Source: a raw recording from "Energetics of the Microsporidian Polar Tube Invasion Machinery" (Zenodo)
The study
The authors examine the energetics of the polar tube, the invasion apparatus of microsporidian parasites. Live Anncaliia algerae spores are filmed in a polar tube firing (germination) assay in medium with 0, 0.5, 1, 2, 3 or 4% methylcellulose, a thickener that raises the viscosity of the medium; 0% is the control.

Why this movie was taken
It is one of many clips, several per concentration, collected so that spores can be compared across viscosities. It has one greyscale channel of high-speed transmitted light (exact contrast method uncertain) and no fluorescent marker; brightness reflects refraction and focus. There are 285 frames, 7.59 ms apart (about 132 per second), from 0 to 2.15 s; 0.1524 µm per pixel; field 54.4 by 65.7 µm. Time 0 is only the clip start: the germination trigger, its timing and the temperature are not given. The authors cropped the clip in space and time around one spore, but which one is not marked, and other spores and their tubes may be in view. Light smoothing and a fixed nonlinear contrast curve boost faint detail; objects outside the focal plane may be blurred or missed. The record does not say whether the stage and medium were still.

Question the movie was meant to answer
How do spores and any polar tubes behave over time in medium of this viscosity?

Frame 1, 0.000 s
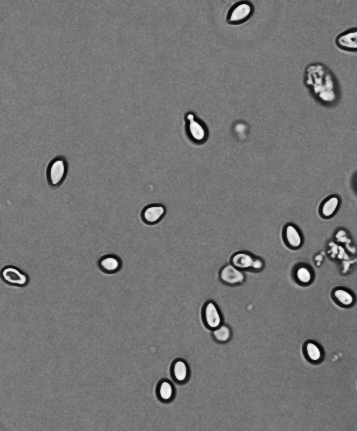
The parasites here are spores of *Anncaliia algerae*, dormant cells about 4 µm long, each enclosed by a protein coat over a chitin-rich wall. From other work, each intact spore holds a polar tube coiled around the infectious sporoplasm, with a membranous polaroplast near the anchored front end and a vacuole at the back. Once germination is triggered, internal pressure is thought to rise and the tube bursts from the front, probably turning inside out as it extends. It reaches many times the spore's length, often within a second or so, and carries the sporoplasm into a host. The thickened medium (1% methylcellulose) should raise the drag on the moving tube, testing how the spore meets that cost.

At this moment no extended tube is visible. Most spores are plump, with bright interiors and strong dark rims, as expected of dense, still-loaded cells, although the coil itself is not resolved. The spore at the left edge has a darker centre and may have discharged or been damaged, though focus could contribute. Two paler, weakly rimmed bodies touch other spores, one angular and one round and about 3 µm across. They could be spent spores or sporoplasms already released. Two spores carry a small refractile bead at one end, which could be extruded material, an emerging tube or attached debris; only later motion can tell. The granular clumps are probably host-cell debris.

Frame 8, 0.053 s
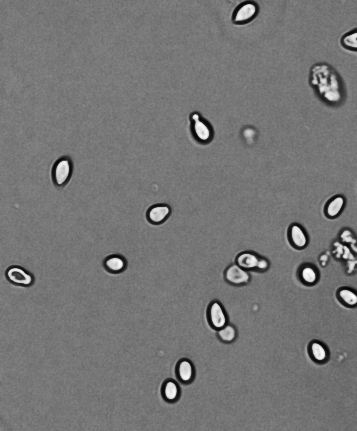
No spore visibly fires in these 53 ms. The plump spores keep their bright interiors and thick dark rims, so there is no sign yet of the sudden loss of contents that discharge would bring. Both spores with a terminal bead keep it attached, about the same size and with no filament growing from it. That weakens the idea that the beads are rapidly emerging tubes, because a tube in mid-firing would probably have lengthened visibly in this time. Stalled extrusion or attached material remains possible.

Spores and debris all shift together by just under 1 µm, which points to carriage by the medium or movement of the stage, not to spore activity. One faint, out-of-focus body near the upper beaded spore also moves steadily relative to the spores, by a further micrometre or so. It may be a particle in a different layer of flow, though material on an out-of-focus tube cannot be ruled out.

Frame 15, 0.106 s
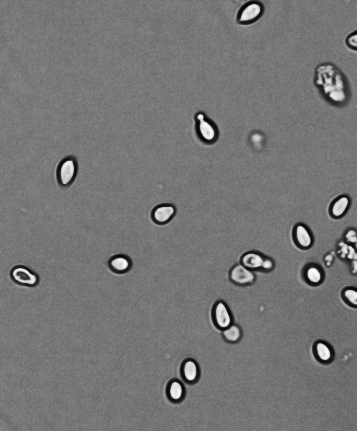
The spores still hold their charge: none fires in this interval. The plump cells keep bright interiors and thick dark rims, and no filament leaves either pole, so any pressure rise inside them is not yet visible as discharge. Both terminal beads keep their size and attachment. Over more than 100 ms, this makes a rapidly extending tube increasingly unlikely there. The lower beaded spore has a darker patch inside, which could mean partly lost or rearranged contents, but the patch shows no sustained change to mark an event in progress.

The spores and debris again shift together by about 0.7 µm, which is passive transport. The faint body near the upper beaded spore moves nearly 1 µm farther, and several small faint particles elsewhere move in roughly the same direction relative to the spores, by smaller amounts. That favours flow at different depths in the medium over the earlier alternative of cargo on an unseen tube, though it does not exclude it.

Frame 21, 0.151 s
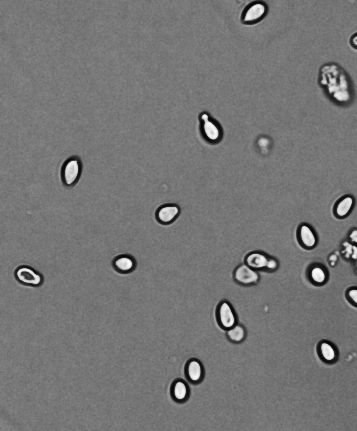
The spores remain unfired through another 45 ms. Dense, loaded interiors persist in the plump cells and no tube emerges from either pole, so any build-up of pressure still falls short of visible discharge. Both terminal beads stay fixed to their spores without lengthening, as expected of stalled extrusion or attached material. The darker patch in the lower beaded spore and the dark fleck in the elongated spore below it vary only slightly, with no progressive emptying. The paler neighbours likewise keep their shape, so if they have discharged, they did so before this clip.

The shared drift keeps its pace, about 0.65 µm in this interval. It follows one straight line and preserves spacing and orientation, which suits spores settled on a moving stage. The faint body again outpaces them, by about 0.75 µm and mostly across that line, and its small lower lobe becomes clearer, probably through tumbling or a change of depth. No connecting tube is visible.

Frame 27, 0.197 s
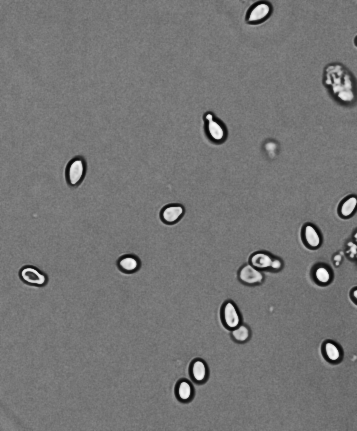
The spores stay dormant-looking and loaded through another 46 ms. The plump cells keep their dense interiors and thick rims, no filament leaves either pole, and none shows the loss of contents that would follow sporoplasm transfer. If any of them is already triggered, its internal changes do not yet show. With no tube extending, the thickened medium's extra drag has not yet been tested here.

Both terminal beads remain fixed in size and attachment, now over nearly 0.2 s, so they look like static material rather than active extrusion. The internal patch of the lower beaded spore and the fleck in the elongated spore show no lasting change.

The shared drift carries the spores about 0.7 µm with their spacing and orientation preserved, much the same speed as before. The faint body again outruns them, by roughly 0.8 µm, with no visible link to a spore, still most consistent with a particle carried in another layer of the medium.

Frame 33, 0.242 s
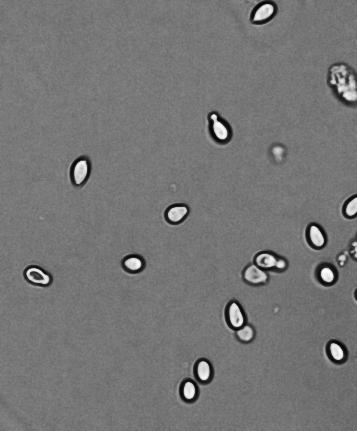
No spore fires during these 45 ms. The plump cells still hold dense interiors behind thick rims and no filament leaves any pole, so their tubes presumably remain coiled inside. A quarter of a second without discharge does not show that 1% methylcellulose is holding them back, because the time of triggering is unknown and spores commonly germinate out of step.

The two terminal beads still neither grow nor detach, and the internal patch and fleck in the lower spores persist without progressive change. The paler cells touching the lower beaded spore and the elongated spore keep their outlines and contacts, so nothing visible is passing between the partners.

The whole group is carried about 0.7 µm with its spacing preserved, again passively. The faint body gains roughly another 0.75 µm on the spores, and a tiny particle near the left-hand spores also outpaces them, which adds support for flow at other depths.

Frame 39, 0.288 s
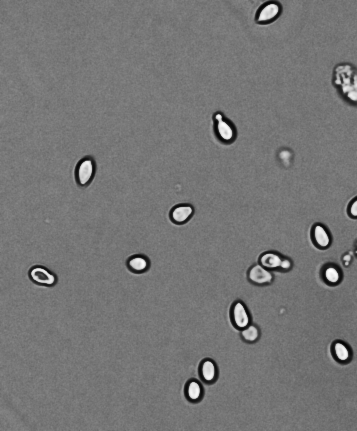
The spores remain in their loaded, undischarged state for another 46 ms: the plump cells keep dense interiors and thick dark rims, and no tube leaves a pole. A triggered spore could still be building pressure, since the rigid wall would probably hide that until the front end gives way, but nothing here separates such a spore from a resting one. Both terminal beads stay the same size and attached. The internal patch and fleck in the lower spores only flicker, and the paler partner cells keep their contacts, so no progressive emptying or transfer is under way.

The group is again carried about 0.7 µm with its spacing intact. The faint body gains roughly another 0.7 µm on the spores while its lower lobe changes slightly in clarity, and tiny particles beside other spores gain smaller distances, still fitting passive carriage at other depths.

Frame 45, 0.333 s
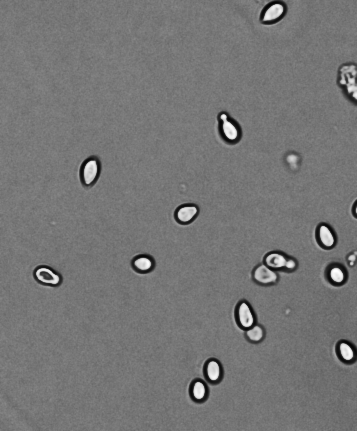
The spores stay loaded and unfired for another 45 ms. The plump cells keep dense interiors and thick dark rims, and no tube leaves any pole, so a third of a second has now passed without visible discharge. The two terminal beads neither lengthen nor detach. The internal patch of the lower beaded spore and the fleck in the elongated spore show no trend beyond brief flicker, so neither cell appears to be emptying. The darker-centred spore on the left is equally stable, which fits a condition that predates the clip, whether earlier discharge or damage.

Passive carriage continues at about 0.75 µm per interval, with spacing and orientation kept. The spore at the right edge is being carried out of view, so any later firing there would be missed. The faint body gains about another 0.7 µm on the spores, again with no visible tether.

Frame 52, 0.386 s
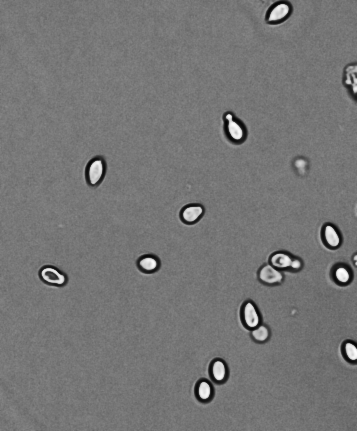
The spores stay loaded and unfired for another 53 ms. The plump cells keep dense interiors and thick dark rims, and no tube leaves a pole, so any pressure building inside a triggered spore is still contained by its wall and anchored front end. Both terminal beads remain the same size and attached at nearly 0.4 s, which continues to favour static material over an advancing tube. The internal patch of the lower beaded spore and the fleck in the elongated spore persist without a trend, and their paler partners keep their outlines and contacts, so there is no sign of emptying or transfer.

Passive carriage moves the group about 0.8 µm, at much the same speed as before, with spacing and orientation preserved. It has now taken the right-edge spore out of view, still unfired when last seen. The faint body gains roughly another 0.85 µm on the spores with no visible tether, again fitting transport at another depth.

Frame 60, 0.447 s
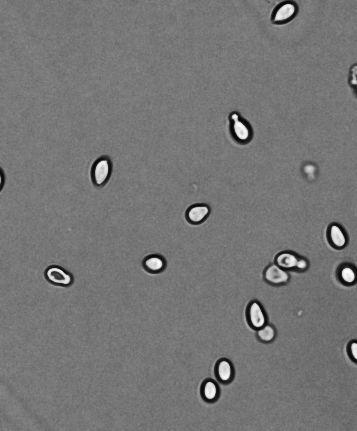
The spores stay dormant-looking and loaded for another 61 ms. The plump cells keep dense interiors behind thick rims and no tube leaves any pole, so whatever pressure they hold is still contained. Both terminal beads stay attached without growing. The lower beaded spore's patch and the elongated spore's fleck show no progressive change, so neither cell appears to be emptying.

Steady carriage of about 0.85 µm, with spacing and orientation kept, brings another dark-rimmed spore partly into view beside the left-hand group. The pace has stayed near 14–16 µm/s since the start, as expected of one uniform motion shared by settled cells and not of activity in any of them.

The faint body gains about 1 µm on the spores and a tiny particle on the left about 0.7 µm, again fitting flow at other depths. A broad, faint line far from the spores, in the lower left corner, is too blurred to identify as a tube.

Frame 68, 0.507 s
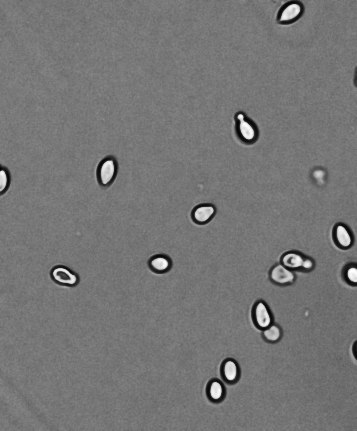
The spores stay loaded and unfired for another 61 ms, now past half a second. The plump cells keep dense interiors behind thick rims, and no tube leaves a pole. The spore entering beside the left-hand group now shows a bright interior of its own, so it also looks undischarged. Both terminal beads stay fixed in size and attachment. The lower beaded spore's patch, the elongated spore's fleck and the paler partners show no lasting change, so there is no sign of emptying or transfer.

Passive carriage continues at the same pace, about 0.85 µm, and is taking another spore and the granular debris out at the right. The faint body gains about 1 µm on the spores and the tiny particle on the left about 0.8 µm, in the same direction, which strengthens the case for flow over the settled cells rather than cargo on a hidden tube. The blurred line in the lower left corner moves with the spores without lengthening clearly, so it may be a passive out-of-focus fibre or old tube, but its identity stays open.

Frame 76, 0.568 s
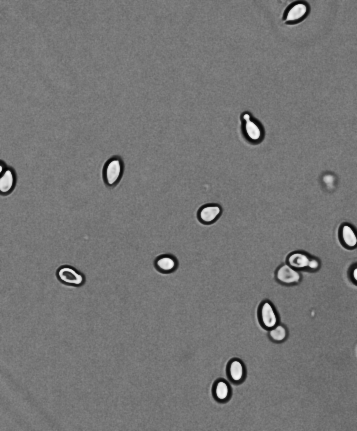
The spores stay loaded for another 61 ms. The plump cells keep dense interiors behind thick rims, and no tube leaves a pole, so no discharge is yet testing the drag of the thickened medium. The uppermost spore may be about to change: at the end of the interval its rim looks notched at the narrow end, where a tube would leave. This could be the exit site starting to open, but with no filament and no loss of contents, focus or flicker is not excluded. Both terminal beads stay attached without growing, and the marked spores and their paler partners show no progressive emptying or transfer.

The group is again carried about 0.9 µm, bringing into view a second spore that touches the one at the left edge; their contact was probably already there. The faint body gains about 1 µm on the spores and the tiny left-hand particle somewhat less, as expected if they lie at different depths in a moving medium. The blurred line at lower left still shows no clear lengthening.

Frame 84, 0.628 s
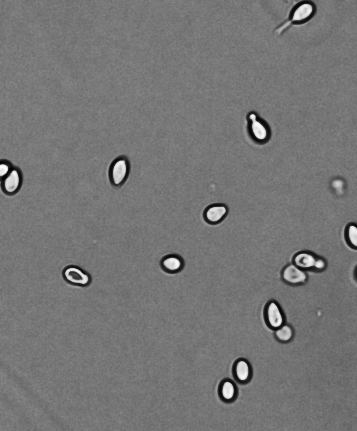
The uppermost spore has begun to fire. A tube grows out of its narrow end, visible as a short stub from about 0.575 s, and reaches roughly 3 µm by the end of the interval. The notch seen there at 0.568 s was probably the front end starting to give way. Growth averages some 50–60 µm/s with no clear pause, the first extension seen here against the thickened medium's drag.

The spore body stays bright and dark-rimmed, as expected if most of the tube and the sporoplasm are still inside. Pressure is probably driving the tube through the opened front end. The tip looks slightly broader than the shaft, which would suit material turning inside out there, but the folding is not resolved.

The other spores in view remain unfired, both beads are unchanged and the shared drift continues, so this discharge is local to one cell.

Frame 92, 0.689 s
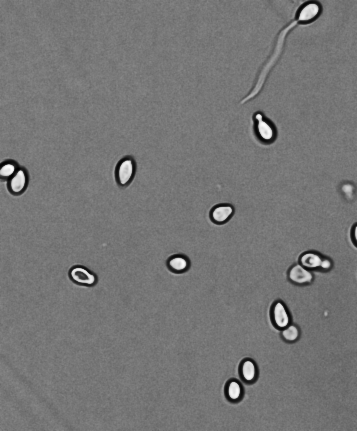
The firing spore's tube is accelerating. It grows from about 3 to 15–16 µm, several spore lengths, with no visible pause. Extension runs at roughly 150 µm/s at first and nearer 300 µm/s over the last 20 ms or so, well above the 50–60 µm/s of its first emergence. The discharge is therefore still gaining speed in the thickened medium, so its driving pressure is probably far from spent.

The bend near the spore stays roughly in place relative to it while new length appears beyond, supporting the idea that tube material everts at the tip. If so, the laid-down shaft need not slide through the medium, so its drag would not rise in step with total length. The tip now tapers, so its earlier broadening is weak evidence for the fold.

The spore body stays bright and dark-rimmed, with no visible recoil, so most of its contents are probably still inside. The other spores remain unfired, including the beaded one near the advancing tip.

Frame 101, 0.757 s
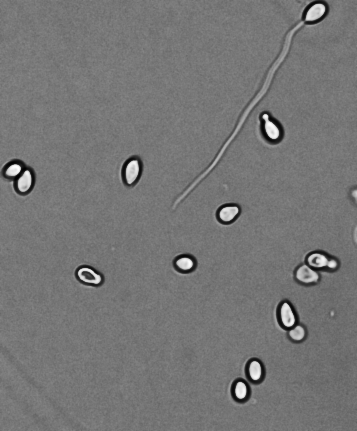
The firing spore is now in a fast, nearly steady phase of discharge. Its tube more than doubles, from about 15 to 35 µm, averaging close to 300 µm/s. After a possible brief burst at the start, extension holds at roughly 250–300 µm/s, so the earlier acceleration has levelled off. Drive and resistance may now be roughly balanced. Fully extended *A. algerae* tubes in other work are considerably longer, so more coil probably remains to be released.

The shaft laid down earlier keeps its course and bends relative to the spore while new length appears at the tip. This strengthens the case for eversion, although the fold itself is unresolved. The tube passes the upper beaded spore without deflecting it or triggering it to fire.

The firing spore shows no recoil. Its interior starts to dull, slightly but steadily from about 0.7 s, while neighbouring spores keep their brightness, so this is a change inside that cell and not a shift of focus across the field. It probably reflects coil and other contents leaving or being diluted. No sporoplasm is visible in the tube or at its tip. The other spores stay unfired.

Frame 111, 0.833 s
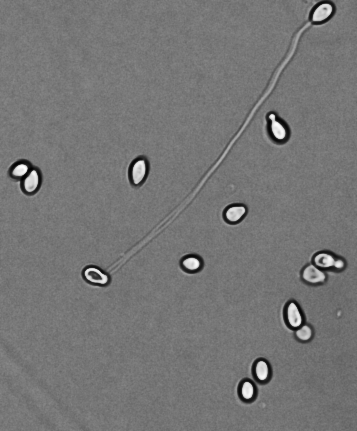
The firing spore keeps discharging at close to its earlier pace, its tube growing from about 35 to 48–49 µm by 0.81 s. That is roughly 250 µm/s, at most slightly slower than before, so the drive still balances the drag. The tip then reaches the darker-centred spore, and almost no further growth is visible over the last 20 ms or so. The coil may be nearly spent, the tip may be blocked, or the tube may be continuing over or under that spore. The distal tube looks fainter and double-edged, probably because it has left the focal plane, which favours hidden growth but does not settle it.

Inside the firing spore a small dark spot appears at the end opposite the tube from about 0.80 s and darkens quickly, while the interior as a whole goes on dulling and neighbouring spores do not change. Its place fits the posterior vacuole. From other work, that vacuole swells during germination (PMC10381864), so it may be expanding as the coil leaves, but medium entering the cell could look similar. No sporoplasm has appeared.

The darker-centred spore is neither pushed nor turned, so no forceful contact or piercing is evident. A speck beside the distal tube fits the drifting particle seen earlier rather than cargo. The other spores remain unfired.

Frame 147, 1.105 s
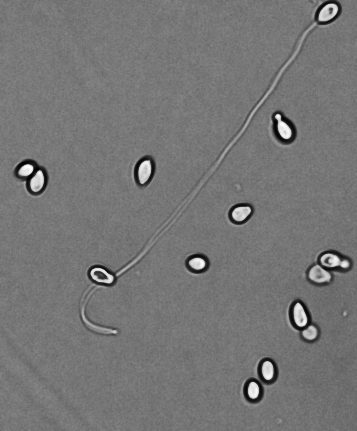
The firing spore finishes extending its tube: growth slows in steps, then nearly stops. The tube passes under or over the darker-centred spore and reappears beyond it at about 0.85 s, so the apparent stall was hidden growth, not a block. It advances at only about 110 µm/s until 0.90 s and roughly half that until about 0.96 s. Its length reaches about 55 µm by 0.88 s and roughly 63–65 µm by 1.06 s, with little gain after. Falling from about 250 µm/s to near zero fits a nearly spent coil, falling pressure, or both, and thickened medium alone need not explain it.

The free end swings through several shapes before settling into a hook, so it is flexible and not anchored, while the older shaft shifts less. A bright knob near 1.01 s is most likely the tube seen end-on where it bends out of the focal plane, since a blurred length continues beyond that point just before and after; no sporoplasm droplet remains. The firing spore's dark rear spot enlarges into a patch, as an expanding vacuole or inflow of medium would, though its rim stays dark.

The other spores remain unfired. The shared drift stops abruptly by about 0.92 s while some specks still drift past, so flow of the medium could contribute to the later swinging.

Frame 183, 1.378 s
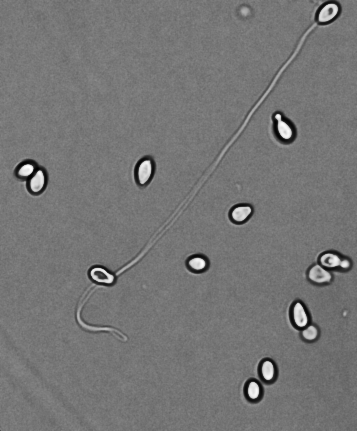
The firing spore's tube has entered a slow terminal phase. Its shaft back to the spore holds its course, while the hook beyond the darker-centred spore widens slightly and its free end turns outward. The visible hook lengthens by about 2–3 µm over 0.27 s, mostly after 1.2 s, or roughly 10 µm/s against 250–300 µm/s in the fast phase. Residual pressure may be feeding out the last tube material, but a tilted end coming into view could give the same apparent gain. The tip's bright point fades into a double-edged end, favouring tilt or focus over retained cargo, and no sporoplasm droplet appears.

The firing spore keeps its dark rim and internal patch, so complete emptying is not evident. The other spores stay unfired.

A blurred body entering near the firing spore and smaller specks still drift past the stationary spores, so flow could bend the free end, although the hook's opposing outward bulge suggests flow is not the whole cause.

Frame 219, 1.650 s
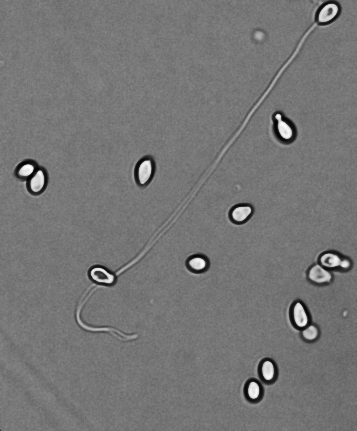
The firing spore's tube is still creeping forward at its free end, gaining about 1.5–2 µm over 0.27 s, or roughly 6 µm/s. Growth is fairly even but slower than in the last interval, as expected if the remaining coil or driving pressure is nearly exhausted. The rest of the hook keeps its place while the added length curves away beyond the former end. This strengthens the case for real addition at the tip over sliding of the whole tube, although a tilted end coming into focus could still contribute.

The blurred body near the firing spore drifts on by about 4 µm, but the shaft does not bend with it, and the new end turns slightly against that drift. Flow therefore explains little of the extension.

The spore keeps its dark rim and internal patch, and no sporoplasm droplet emerges, so completed cargo delivery is not evident. The other spores remain unfired, and both terminal beads are unchanged.

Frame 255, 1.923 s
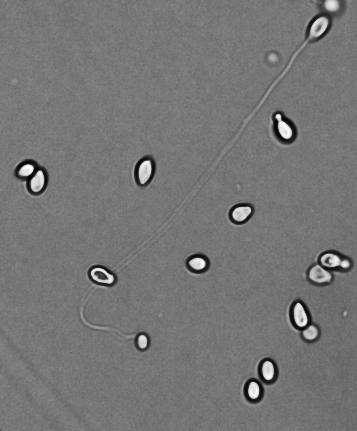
The firing spore delivers its cargo. Its tube creeps on by only about 1 µm up to 1.83 s, then by about 1.85 s a small refractile droplet sits at the free end, and by 1.92 s it has swollen to roughly 2–3 µm across its dark rim, still lobed and elongated. This is almost certainly the sporoplasm, which squeezes through the narrow tube and rounds up on exit. Its transit is not resolved, but delivery follows the end of rapid extension by nearly a second. Other microsporidia show the same order of elongation, stasis during sporoplasm passage, then shortening (PMC10931468).

Once the droplet has appeared, the shaft loses about half its contrast within some 60 ms, consistent with dense contents leaving and the tube narrowing, while neighbouring spores stay equally sharp. The bends near the spore straighten, as if the tube were tightening, and the spore creeps about 0.3 µm. From 1.90 s it jerks toward its tube, about 2.5 µm in all by the end, and the bends return. This looks like tension pulling the spore free of its hold. A blurred body drifting in behind it is far slower and so probably not the cause. The dark patch persists inside, partly smeared by this motion. The other spores remain unfired.

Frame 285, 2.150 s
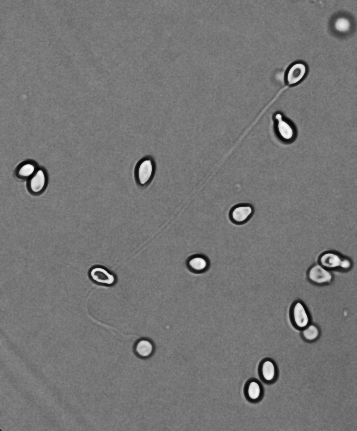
The firing spore's discharge is complete, and its emptied tube is shortening. The sporoplasm rounds up by 1.96 s and is about 3.3 µm across at the end, still at the tube's tip. It also becomes less bright, perhaps through hydration as dense contents relax, though focus could contribute. It now closely resembles the pale round body touching the elongated spore, which may therefore be a sporoplasm released before the clip.

The spore body moves 7–8 µm along its tube toward the cargo, about half of that in the first 40 ms. It then pauses near 2.0–2.04 s while the shaft is wavy, and moves on more slowly, near 30 µm/s, as the shaft straightens. The hook does not lengthen to compensate, so the tube has lost roughly a tenth of its length; such shortening after cargo exit is known from other work (PMC10931468). The blurred body behind the spore drifts steadily at about 15 µm/s in another direction, which argues against flow or a push as the cause of the recoil.

The spore's dark patch widens into a dark centre, while its rim is little narrower than in several unfired spores. The dark centre is the feature it shares with the darker-centred spore, which supports earlier discharge there. No other spore fired.

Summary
An *A. algerae* spore stores a coiled polar tube and infectious sporoplasm inside a stiff wall. Pressure is thought to drive the tube out, probably by eversion, to deliver the sporoplasm.

The spores in view stay unfired until about 0.58 s, when the uppermost one opens at its narrow end. Its tube starts at 50–60 µm/s, accelerates, then holds near 250–300 µm/s from about 0.67 to 0.81 s. The laid-down shaft largely keeps its course while length is added distally, which fits eversion, though the fold is not resolved. A dark spot appears at the spore's rear from about 0.80 s and grows. Extension slows to about 110 µm/s, then nearly stops at 63–65 µm by 1.06 s, and the free end creeps on to nearly 70 µm by 1.83 s.

A droplet, almost certainly the sporoplasm, appears at the tip by 1.85 s and rounds up. The shaft fades, and the spore moves about 10 µm toward its cargo and ends with a dark centre. No other spore visibly fires.

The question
The movie answers the question partly. In 1% methylcellulose, one spore completes the whole sequence: loaded (0.507 s), rapid extension (0.628–0.833 s), slowing and creep (1.105–1.83 s), sporoplasm release (1.85–1.923 s) and tube shortening (to 2.150 s). This viscosity therefore does not prevent firing or delivery into the medium. The other visible spores stay unchanged, but their trigger status is unknown and several leave the view, so their silence is not evidence of inhibition.

One firing cannot show whether viscosity changed speed, length or delay; that needs many spores at each concentration. Late lengths and speeds are approximate because the distal tube leaves focus and passes over or under another spore.

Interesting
1. Sporoplasm release lags the end of rapid extension by nearly a second. A spore filmed in 0% methylcellulose also creeps for roughly a second before its droplet appears, and a stasis phase during cargo passage is known in other microsporidia (PMC10931468). The wait is therefore probably part of normal firing, not a product of the thickener. Whether viscosity lengthens it is open; nuclear-labelled sporoplasm could be tracked across viscosities.

2. The emptied spore recoils in steps, by about 10 µm, roughly 15% of tube length. The shaft straightens just before the spore jerks free, and another spore at 1% does the same, so the emptied tube is probably under tension, with attachment and drag setting the steps. I am fairly confident of the shortening, less of what stores the tension. Pulling on filled and empty tubes with optical tweezers would test elasticity.

3. The dark centre begins as a spot at the rear while the tube is still extending, about a second before cargo release, and ends up resembling the darker-centred spore present from the start. Another firing spore at 1% develops a similar rear spot. This could be an expanding posterior vacuole, which other work reports to swell during germination (PMC10381864), or invading medium. It may mark firing itself more than emptying. Vacuole membrane dyes and medium tracers would test it.

